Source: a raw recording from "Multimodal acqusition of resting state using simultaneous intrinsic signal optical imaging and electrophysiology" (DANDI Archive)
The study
35 sessions from the sensorimotor cortex of two anesthetized squirrel monkeys, imaged at rest while a 32-channel linear electrode array recorded neural activity. The collection was made so that spontaneous blood-related fluctuations could be compared with local neural activity.

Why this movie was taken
It is one session of the collection, not chosen for what it shows, so it may be uneventful. Adult male monkey CS, array in a somatosensory site, no stimulus. No dye: 630 nm light reflected from the cortical surface. Left: still reference photo of surface vessels, repeated in every frame. Right: processed reflectance change (dR/R), apparently filtered to slow fluctuations; mid-gray is none, darker usually means more deoxygenated hemoglobin, brighter less. Fixed contrast, -0.03% to +0.03%. The clip runs 0 to 159 s, 160 frames 1 s apart, each averaging two raw frames (261-580 of 1810), with 0.7 px smoothing. Scale not recorded; the view may be rotated or mirrored. Single cells are not resolved, the electrode signals are not shown, motion was not corrected for this clip, and harsh black-and-white speckle is likely glare, electrode or noise.

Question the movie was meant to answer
Does reflectance across the cortical surface change over time at rest and, if so, where, how fast and in what spatial pattern?

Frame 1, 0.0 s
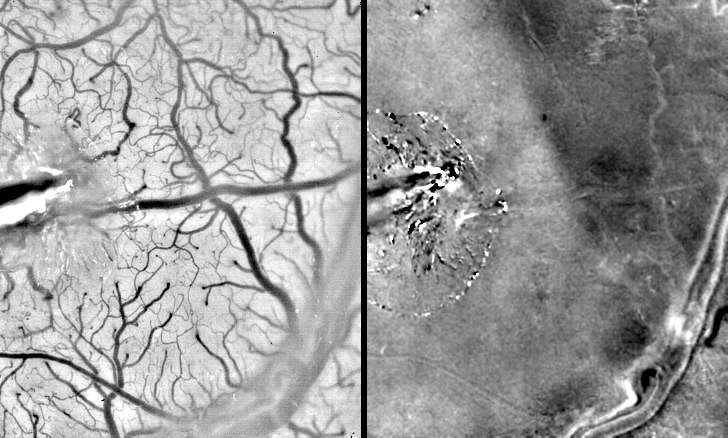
The system is the sensorimotor cortex of an anesthetized squirrel monkey, seen through the blood that supplies it. Pial arteries feed the capillaries among the neurons, and veins drain them. At 630 nm deoxygenated hemoglobin absorbs strongly, so the darkest branching vessels in the reference photo are probably veins. The large transverse vessel is less certain: I call it a vein, but it crosses over the long dark vein and is dark only on its array side. When neurons become more active they use oxygen, and neurovascular signals dilate arterioles, usually delivering more oxygen than is consumed. At rest, arteriolar tone also drifts by itself and with arousal, breathing and blood pressure. With no stimulus, the movie asks where and how fast this balance shifts, although reflectance alone cannot separate neural from purely vascular causes.

The cortex is already uneven. Tissue on the electrode side is brighter, suggesting less deoxygenated hemoglobin, and it meets darker, presumably more deoxygenated tissue along a fairly sharp oblique border. The whole frame averages almost exactly zero, which suggests that a field-wide signal was removed, so these levels are probably relative to the rest of the field. The darkest patches lie near the large transverse vein and beside the large vessel at the cortical margin. The border runs roughly alongside an oblique surface vessel, so it could reflect a vascular territory or, as a guess, a functional boundary. One long dark vein stays closer to neutral than its dark surroundings and so looks like a brighter trace, whereas the paired bright and dark edges of the marginal vessel could be simple movement. Around the array, glare hides the tissue response.

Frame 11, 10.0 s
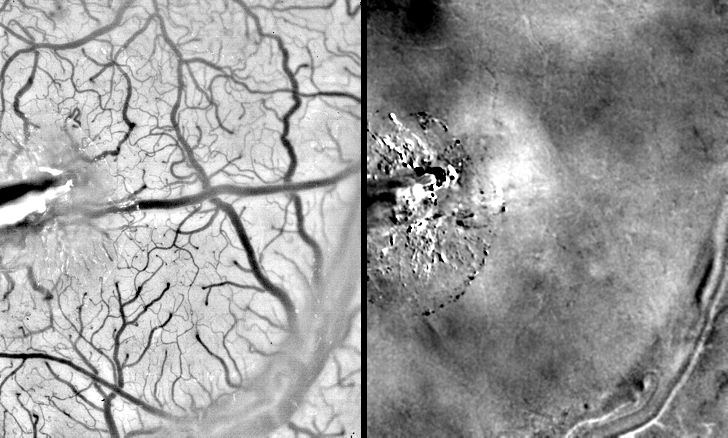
The cortex is redistributing its oxygenation balance within seconds. The tissue beyond the oblique border first darkens a little more toward its far side, with distinct patches flanking the transverse vein at 2-3 s, then recovers from about 5 s and is mostly near neutral by 10 s. That suggests deoxygenated hemoglobin is falling there, either because arterioles deliver fresher blood or because local blood volume drops. The long vein's bright trace fades over the same period as its surroundings return to its level, so it gives no independent sign of changed drainage.

The electrode side does not simply follow. Its broad bright zone shrinks to a compact, brighter focus beside the array, while a separate dark patch grows at the far corner on that side. These opposing changes do not exclude a blood-pressure swing: the frame average stays near zero, probably because a field-wide signal was removed, and such removal can itself create opposite-signed changes, as in resting fMRI [PMC4923135]. Local neural activity or independent arteriolar vasomotion, near 0.1 Hz in anesthetized rats [PMC12715225], could each explain the local pattern. The border's fading shows that it is at least partly a transient state, not a fixed anatomical edge.

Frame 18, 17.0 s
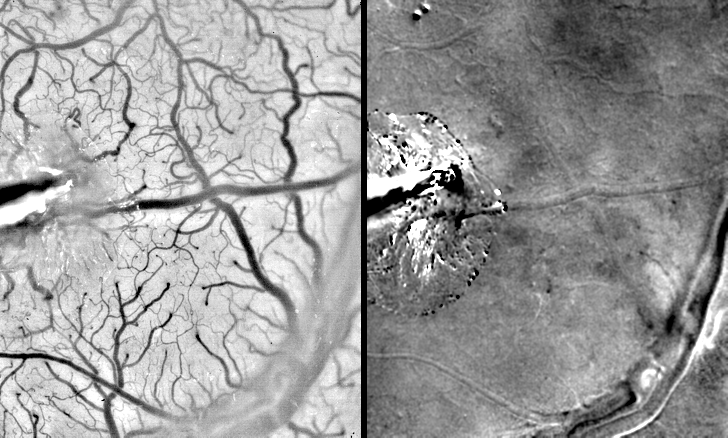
The tissue beside the array completes a local oxygenation swing. Its bright focus intensifies until about 12 s, fades quickly by 15 s, and is replaced by a faint dark patch at 17 s. Deoxygenated hemoglobin there was probably low while arterioles delivered surplus oxygen, then rose as they constricted again. Peak to slight undershoot takes about 5 s, which fits vasomotion near 0.1 Hz or the tail of a response to a spontaneous neural burst, but one swing cannot show a rhythm. Most other patches also flatten toward neutral, except a dark area that persists among the vessels opposite the array, so recovery is regional.

Between 12 and 14 s, paired bright and dark edges appear along the transverse vein and other vessels, and strengthen at the marginal vessel. The cortex probably shifted slightly, so these edges are not evidence of changed oxygenation. The far-corner dark patch shrinks to harsh specks, so my earlier hemodynamic reading of it is less secure.

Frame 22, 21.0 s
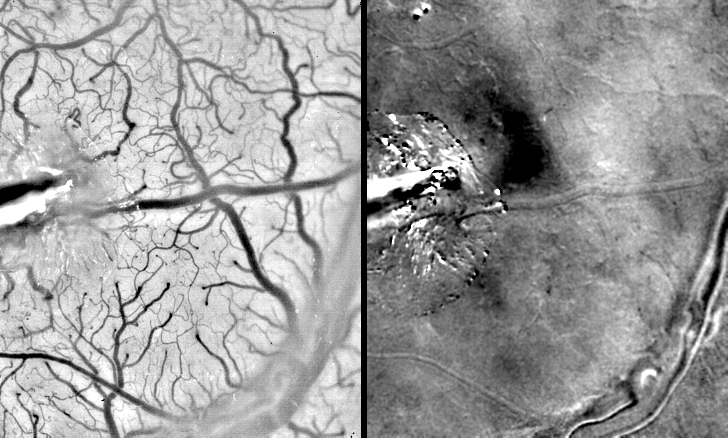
The tissue beside the array enters a strong local deoxygenation, so what I called a slight undershoot at 17 s was only its beginning. Two dark foci appear by 18 s, deepen by 19 s and merge by 20-21 s into one patch that reaches the display limit, hiding any further change in its core. Deoxygenated hemoglobin is probably accumulating because neurons use oxygen faster than flow replaces it, as in the early 630 nm response to stimulation in other cortical studies, or because local arterioles constrict.

The patch stops near the oblique surface vessel and the transverse vein, while tissue across the oblique vessel brightens and the dark area opposite the array clears. The initial contrast has thus reversed across a similar border, strengthening the case for separately regulated territories, vascular or functional. Bright peak to still-growing darkness already spans 9 s, slower than a 0.1 Hz half-cycle, although filtering may shape the swing. A weaker dark patch also forms on the other side of the transverse vein.

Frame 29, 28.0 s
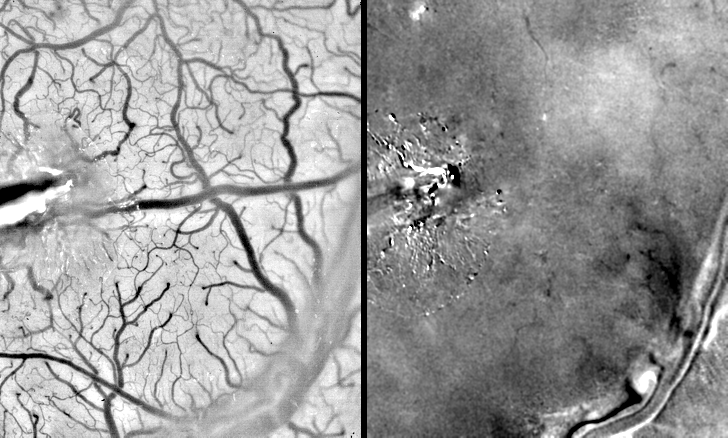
The tissue beside the array recovers from its deoxygenation while a separate region near the cortical margin begins its own. The array patch stays at the display limit through 22 s, shrinks toward its core by 24 s and is almost neutral by 27-28 s. Arterioles are probably restoring flow, or oxygen use is falling. No bright overshoot follows yet, so the classic dip-then-surplus response is not seen here. Tissue across the oblique vessel stays bright, only retreating from the transverse vein, so the two territories are not simply opposed.

Near the margin, a fine vessel darkens by 26 s, and a broad patch spreads around it by 28 s. No dark front crosses the intervening tissue, which favors a new local episode over spread. Deoxygenated hemoglobin may be rising in draining venules, but the marginal vessel's paired edges are changing, so movement may contribute to the thin lines. The transverse vein's edges vanish, supporting small displacement there.

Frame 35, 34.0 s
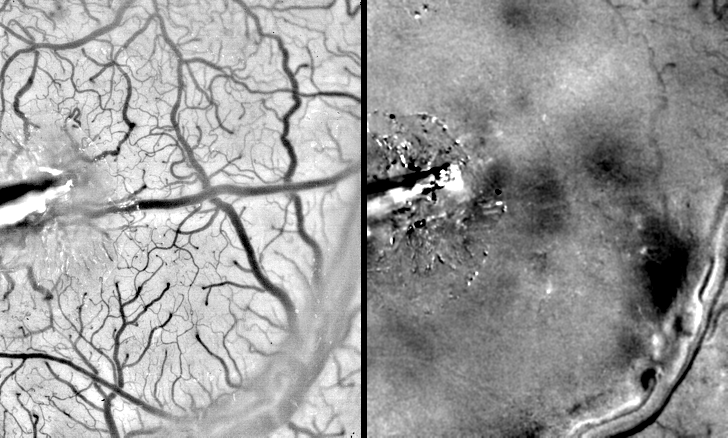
The cortex now deoxygenates in several separate places at once. The marginal episode deepens to the display limit by 30-31 s, holds there, and its core is shrinking by 34 s. It is now broad tissue darkening rather than thin lines, and it outlasts reversals in the neighbouring vessel's edges, so movement alone cannot explain it.

From 29-31 s, three smaller foci grow in place: beside the array, across the transverse vein, and beyond the oblique vessel. Tissue between them stays lighter, so no traveling front is seen. The surrounding cortex brightens, but with the field-wide signal apparently removed this does not exclude a blood-pressure change on which the foci are superimposed. Linked neural patches using oxygen together could produce this, as correlated resting fMRI signals within monkey somatosensory cortex suggest [PMC5167001]; separate arterioles constricting together could too.

The middle focus lies on both sides of the vein, and another lies beyond the oblique vessel, which weakens my earlier case that these vessels bound the territories. By 34 s the array focus is softening, while the one beyond the oblique vessel remains broad.

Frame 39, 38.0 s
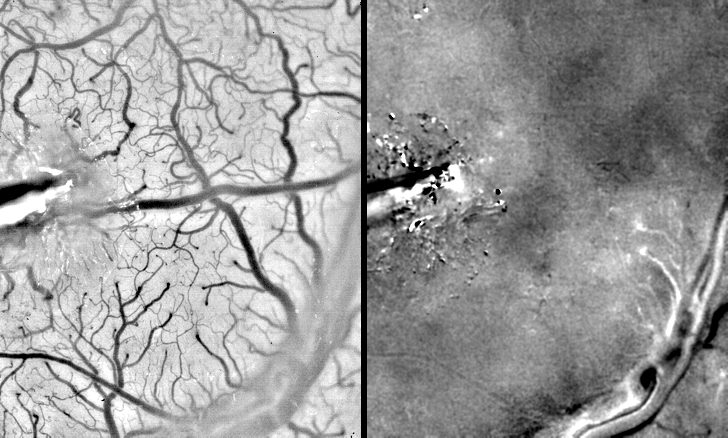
The cortex near the margin is being resupplied with oxygenated blood, and its drainage shows this most clearly. The saturated dark patch shrinks to a sliver by 36 s and is nearly gone by 38 s. Meanwhile, a tree of fine vessels brightens within it: points at its outer tips are visible first, then a thin branch from 35 s, then thicker limbs converging toward the marginal vessel. These are probably venules receiving less deoxygenated blood as it leaves the recovering tissue, with the points marking where they surface. The brightening is mostly one-sided, unlike the marginal vessel's paired edges, so movement is a weaker explanation. This fits arteriolar dilation after a local deficit, although filtering can exaggerate an overshoot.

Beyond the oblique vessel, the focus loses contrast as the formerly bright cortex around it darkens broadly, so deoxygenation is becoming regional there. Fine dark lines persist in the focus, perhaps venules still carrying deoxygenated blood. The array and transverse-vein foci fade, so recovery again differs by region.

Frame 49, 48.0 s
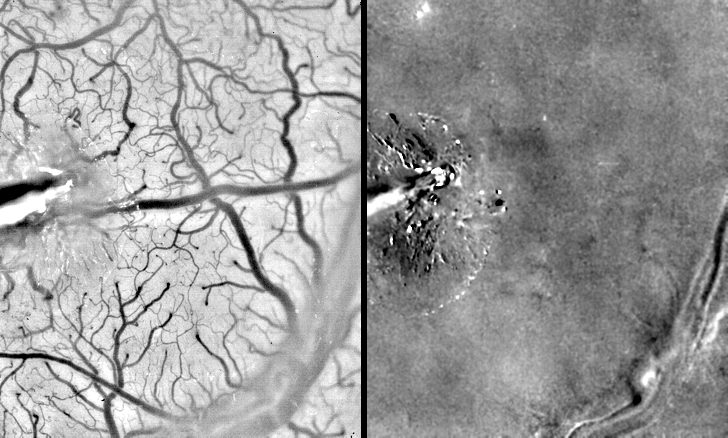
The cortex is returning toward balance, but its territories recover in a different order. Near the margin, the vessel tree dims from 40 s and is almost gone by 43 s, while the tissue around it is still diffusely bright and settles only by 46-48 s. In this swing the fine vessels passed neutral about a second before the tissue beside them. Venules simply draining that tissue should brighten with or after it, so my washout reading of the tree is weaker. Brief vessel narrowing, which removes absorbing blood, could also contribute.

Beyond the oblique vessel, the regional deoxygenation breaks into patches at 40-41 s and clears by 43-45 s. Meanwhile, the weakened focus at the transverse vein slides toward the array by roughly an eighth of the image width, fading midway, then darkens again, peaks near 43 s and fades to a faint remnant by 48 s. Deoxygenation may have travelled this short distance, or neighbouring neural or arteriolar sites may have peaked in turn; it does not recur at one fixed spot. Nearby glare is also changing.

By 48 s the tissue is mostly near neutral, a quiet phase between episodes. Fine dark lines appear beside the marginal vessel, but its edges reverse at the same time, so displacement may produce them.

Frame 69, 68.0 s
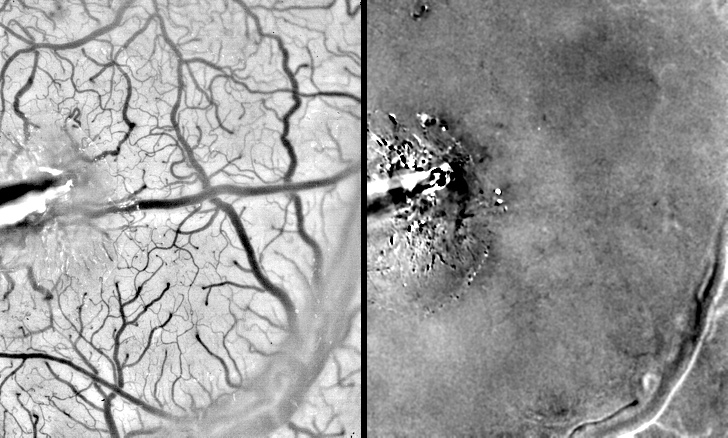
The cortex's quiet phase ends with a new deoxygenation along the long vein, across the transverse vein from the margin. Tissue there darkens faintly by 55 s, strongly by 58 s, and then shrinks to a weak remnant by 68 s. Neurons may be outpacing oxygen supply, or arterioles may be constricting. The long vein stands out as lighter at 65 s because it is already near neutral while nearby tissue is still dark, so it is not simply reporting that tissue's drainage; a narrower vein, blood from elsewhere or slight movement could explain it.

The margin does not act as one unit. Tissue along its lower stretch brightens by 58 s, while the site of the 30 s episode is mildly dark and brightens only around 64-65 s. Neighbouring marginal territories therefore differ in phase by several seconds, which suggests separate local control. Fine vessels in the tissue between array and margin darken at 58-65 s, perhaps venules carrying more deoxygenated blood.

Tissue at the array tip darkens from about 50 s, is deepest near 54 s, eases, and darkens again by 64-65 s. It may be deoxygenating at a previously active site, but the glare intensifies alongside it, so this is uncertain.

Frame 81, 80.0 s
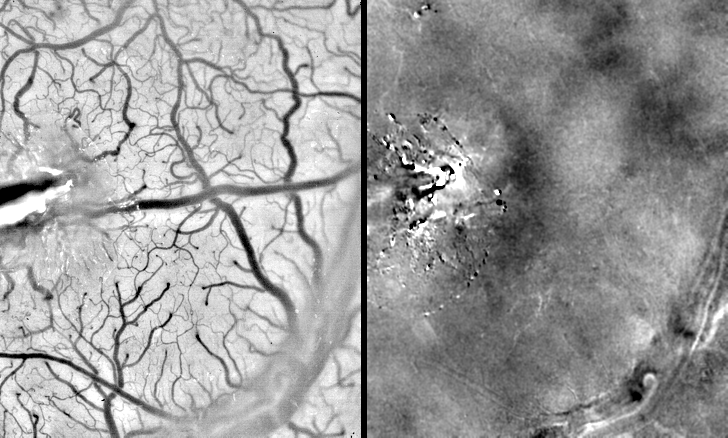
The cortex enters another round of deoxygenation, and this time the dark zones change place as they grow. After near-neutral tissue at 70 s, darkness appears at the edge of the array glare by 72-74 s, strengthens about a tenth of the image width farther out by 76-78 s, and extends across the transverse vein as a crescent, while tissue behind and ahead of it brightens by 80 s. Along the long vein, dark foci appear successively from its upper end toward the transverse vein. This could be a vasomotor or neural wave, or separate sites peaking in turn; unlike at 29-31 s, growth purely in place does not describe it well. In anesthetized rats, slow vasomotion can travel as a band along surface arteries [PMC12715225].

Near the margin, tissue brightens around 76-78 s, and now the stretch that brightened at 58 s and the one that followed at 64-65 s rise together. Their shared timing is therefore variable, and no fixed period can be read from these upswings. Fine vessels that darkened at 58-65 s now look faintly bright, probably carrying less deoxygenated blood or narrowing. The array-tip darkness flips to brightness with the glare, so my suggested deoxygenation there is unreliable.

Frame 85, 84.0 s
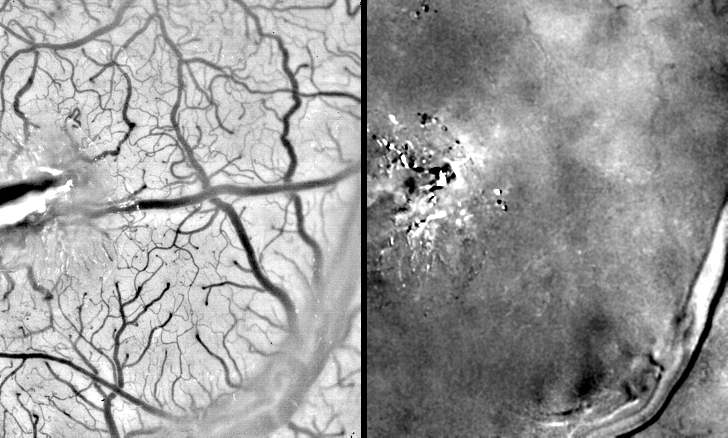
The cortex hands its deoxygenation from one region to another. The crescent beyond the array fades by 83 s, leaving only a faint wedge farther out. Along the long vein, the upper focus clears in place, while the larger one shrinks toward the far side and bright tissue fills in behind it. Arterioles there are probably delivering oxygen faster than neurons use it. The displaced remnants modestly favor a moving vasomotor or neural wave, though sites recovering at different times could look the same.

Along the lower margin, a new dark patch appears by 82 s and deepens through 84 s, as deoxygenated hemoglobin probably rises again after the upswing at 76-78 s. The marginal site that darkened at 30 s only falls back to neutral, so this is a local turn rather than a swing of the whole margin. The marginal vessel's paired edges intensify to the display limits over the same seconds, so movement may contribute, but the patch extends well into tissue. The long vein looks like a faint dark line at 84 s mainly because the tissue beside it is bright; the vein itself is near neutral, so this is no sign of changed drainage. Cortex on the array side of the field also darkens mildly.

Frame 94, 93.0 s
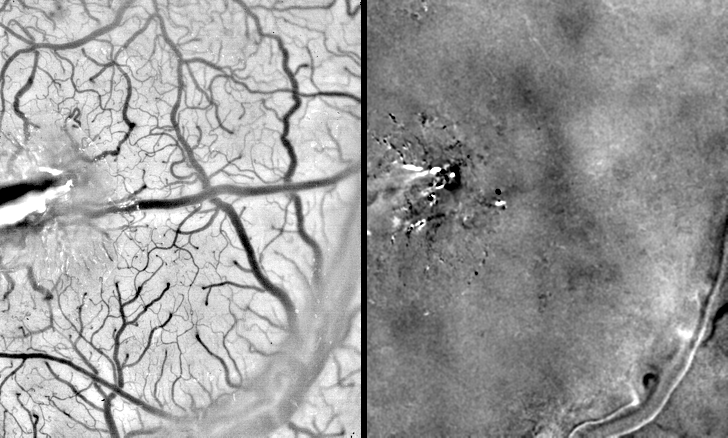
The cortex relaxes toward balance in most regions while a narrow strip alongside the oblique vessel becomes more deoxygenated. The wedge left by the earlier crescent does not travel on. It lengthens from 86 s and links with a separate focus that strengthens in place, forming by 90-93 s a band that crosses the transverse vein. Within it, neurons may be outpacing supply or arterioles constricting. Its middle shifts slightly back toward the array, if anything, which weakens my outward-wave reading and favors neighbouring sites peaking in turn. Its course near the vessel hints at a vascular territory, but it does not trace the vessel exactly.

Tissue near the margin recovers, its dark patch breaking up by 86-87 s and mostly clearing by 90 s. The upper marginal site brightens by 89 s and the lower one by 92 s, only 11-13 s after their previous upswings, so the margin is not keeping a steady beat. The marginal vessel's edges thin over the same period, so movement contributes. The bright cortex beyond the oblique vessel peaks around 86-88 s, then fades. The long vein's dark line also disappears, too ambiguous to read as drainage.

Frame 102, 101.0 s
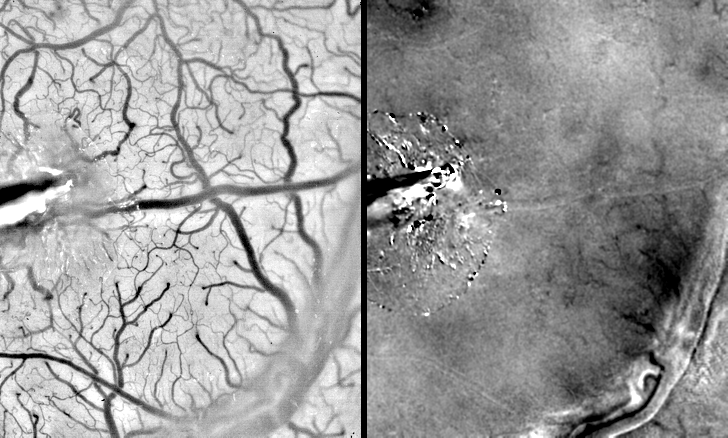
The cortex beside the marginal vessel swings abruptly into deoxygenation as the band along the oblique vessel dissolves. The band fades in place by 97-98 s, further weakening the outward-wave reading. Marginal tissue stays mildly bright through 96 s. Fine vessels within it darken by 98 s, and a broad patch then forms, reaching the display limit by 100-101 s, with dark branches extending toward the transverse vein.

Vessels precede tissue here by about a second, as they did at 26-28 s and in the brightening from 35 s. Venules passively draining the tissue should not lead it, so vessels filling with more blood may contribute alongside rising deoxygenated hemoglobin. The transverse vein's thin bright trace, the changing marginal edges and the growing glare suggest simultaneous movement, which could sharpen these fine lines but hardly explains the broad patch.

This episode takes in both the upper and lower marginal sites, whereas near 84 s only the lower one darkened. The margin's territories therefore sometimes turn together and sometimes separately, with widely varying strength.

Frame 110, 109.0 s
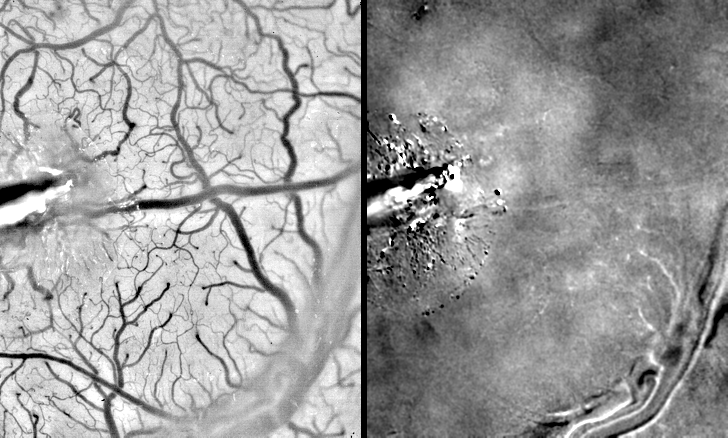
The cortex near the margin is resupplied after its broadest deoxygenation, while a second site passes through its own brief episode. The marginal patch is broadest around 102 s, then retreats toward the large vessel and is mostly gone by 108 s. Fine vessels within it begin to brighten by 106 s and form a clear tree by 108-109 s, including at least one spot that was dark at 101 s, while the surrounding tissue is only near neutral. The vessels pass neutral about a second before the tissue. This repeats the 26-38 s sequence and suggests a recurring local vascular response: vessels probably fill, then narrow or carry less deoxygenated blood. The marginal vessel's edges also change, so movement may sharpen the tree.

Between the oblique vessel and the long vein, a compact focus grows in place, is strongest at 104-106 s and fades by 108 s. A fine dark line outlasts it, perhaps a venule still draining deoxygenated blood, unlike the leading vessels near the margin.

By 109 s, cortex farther beyond the oblique vessel darkens mildly while the array side brightens, restoring a weak version of the initial regional contrast.

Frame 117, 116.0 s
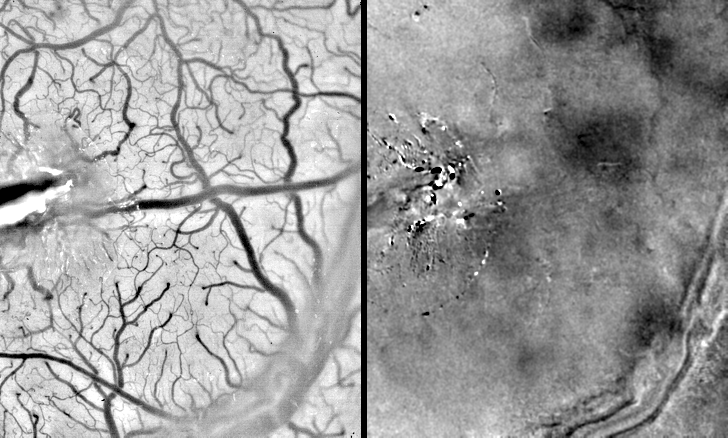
The cortex beyond the oblique vessel enters a broad deoxygenation, then recovers piecemeal. Its far corner, around the upper long vein, deepens from 109 s to the display limit by 111-112 s while tissue just beyond the array tip brightens. That opposition does not exclude a blood-pressure fall, since the field-wide signal has apparently been removed and one large dark region would make the rest look brighter. By 114 s the dark region breaks into separate patches. The one between the oblique and long veins strengthens late, extends slightly toward the array and remains compact at 116 s as the corner recovers. Oxygen use or arteriolar tone is probably reversing at different times across neighbouring sites, although a short-range wave is possible.

Near the margin, the bright tree peaks around 108-110 s with mildly bright tissue and fades by 114 s, as a small dark patch forms beside the marginal vessel. At the upper marginal site this upswing comes about 22 s after the one near 89 s, twice the previous interval, so timing there is irregular. Vessel edges shift between 112 and 114 s, so movement may contribute to the fine lines.

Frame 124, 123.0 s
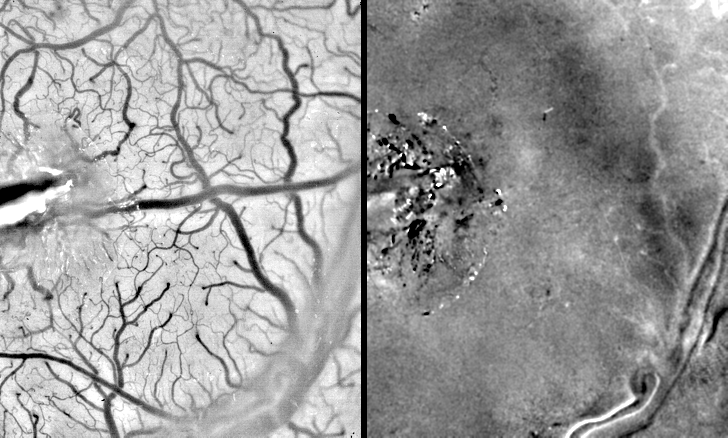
The cortex beyond the long vein is resupplied with oxygenated blood, and this time its drainage appears to follow. The dark far corner clears by 120 s and brightens to a peak at 123 s. The long vein rises with it, slightly later, and stands out at 121-122 s, with fine branches appearing in the bright territory. Where it crosses the transverse vein, its trace at 123 s is only less dark than the newly darkened tissue on either side, so that segment is not clearly better oxygenated. The order in the upper segment fits venous blood leaving the recovered territory with less deoxygenated hemoglobin. The mostly one-sided trace makes movement less likely, though narrowing remains possible.

The focus between the oblique and long veins holds through 118 s, then loses its core and stretches into an oblique band. With the new patches near the margin, it leaves deoxygenation concentrated along the resupplied territory's edge. Neighbouring arteriolar or neural sites may be switching in turn.

The small marginal dark patch fades by 121 s, and nearby fine vessels brighten by 122-123 s even though the upper marginal tissue is darkest about then. Strong edge changes at the marginal vessel limit that reading.

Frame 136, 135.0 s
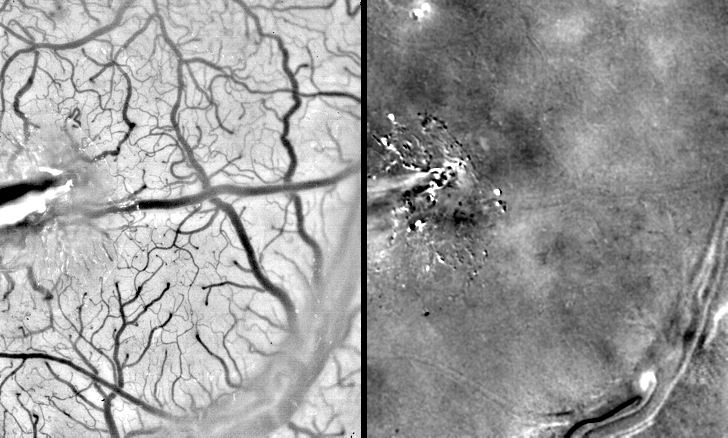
The cortex shifts its deoxygenation toward the array as the territory around the long vein returns to balance. Patches flanking the transverse vein clear by 127 s. The band between the oblique and long veins contracts, then darkness builds near the array tip by 129 s, peaks around 130 s, eases, and persists as a compact focus at 135 s with brighter tissue behind it. This could be a wave travelling opposite to the suggested outward one. However, both sites are dark at 127 s and another focus grows separately on the array side, so neighbouring neural or arteriolar sites peaking in turn fits at least as well.

The far corner loses its brightness by 130 s, but the long vein stays moderately bright and its trace fades only by 132-134 s, as tissue beside it brightens to match. A vein draining only that corner should have fallen with it, so the drainage reading is weaker; slower venous washout or blood from other tissue could sustain it. Near the margin, fine vessels turn from bright to dark by 129-131 s, with only mild tissue darkening afterwards, so vessels lead again. Edges reverse at the marginal vessel and thin lines appear along the transverse vein, so movement contributes.

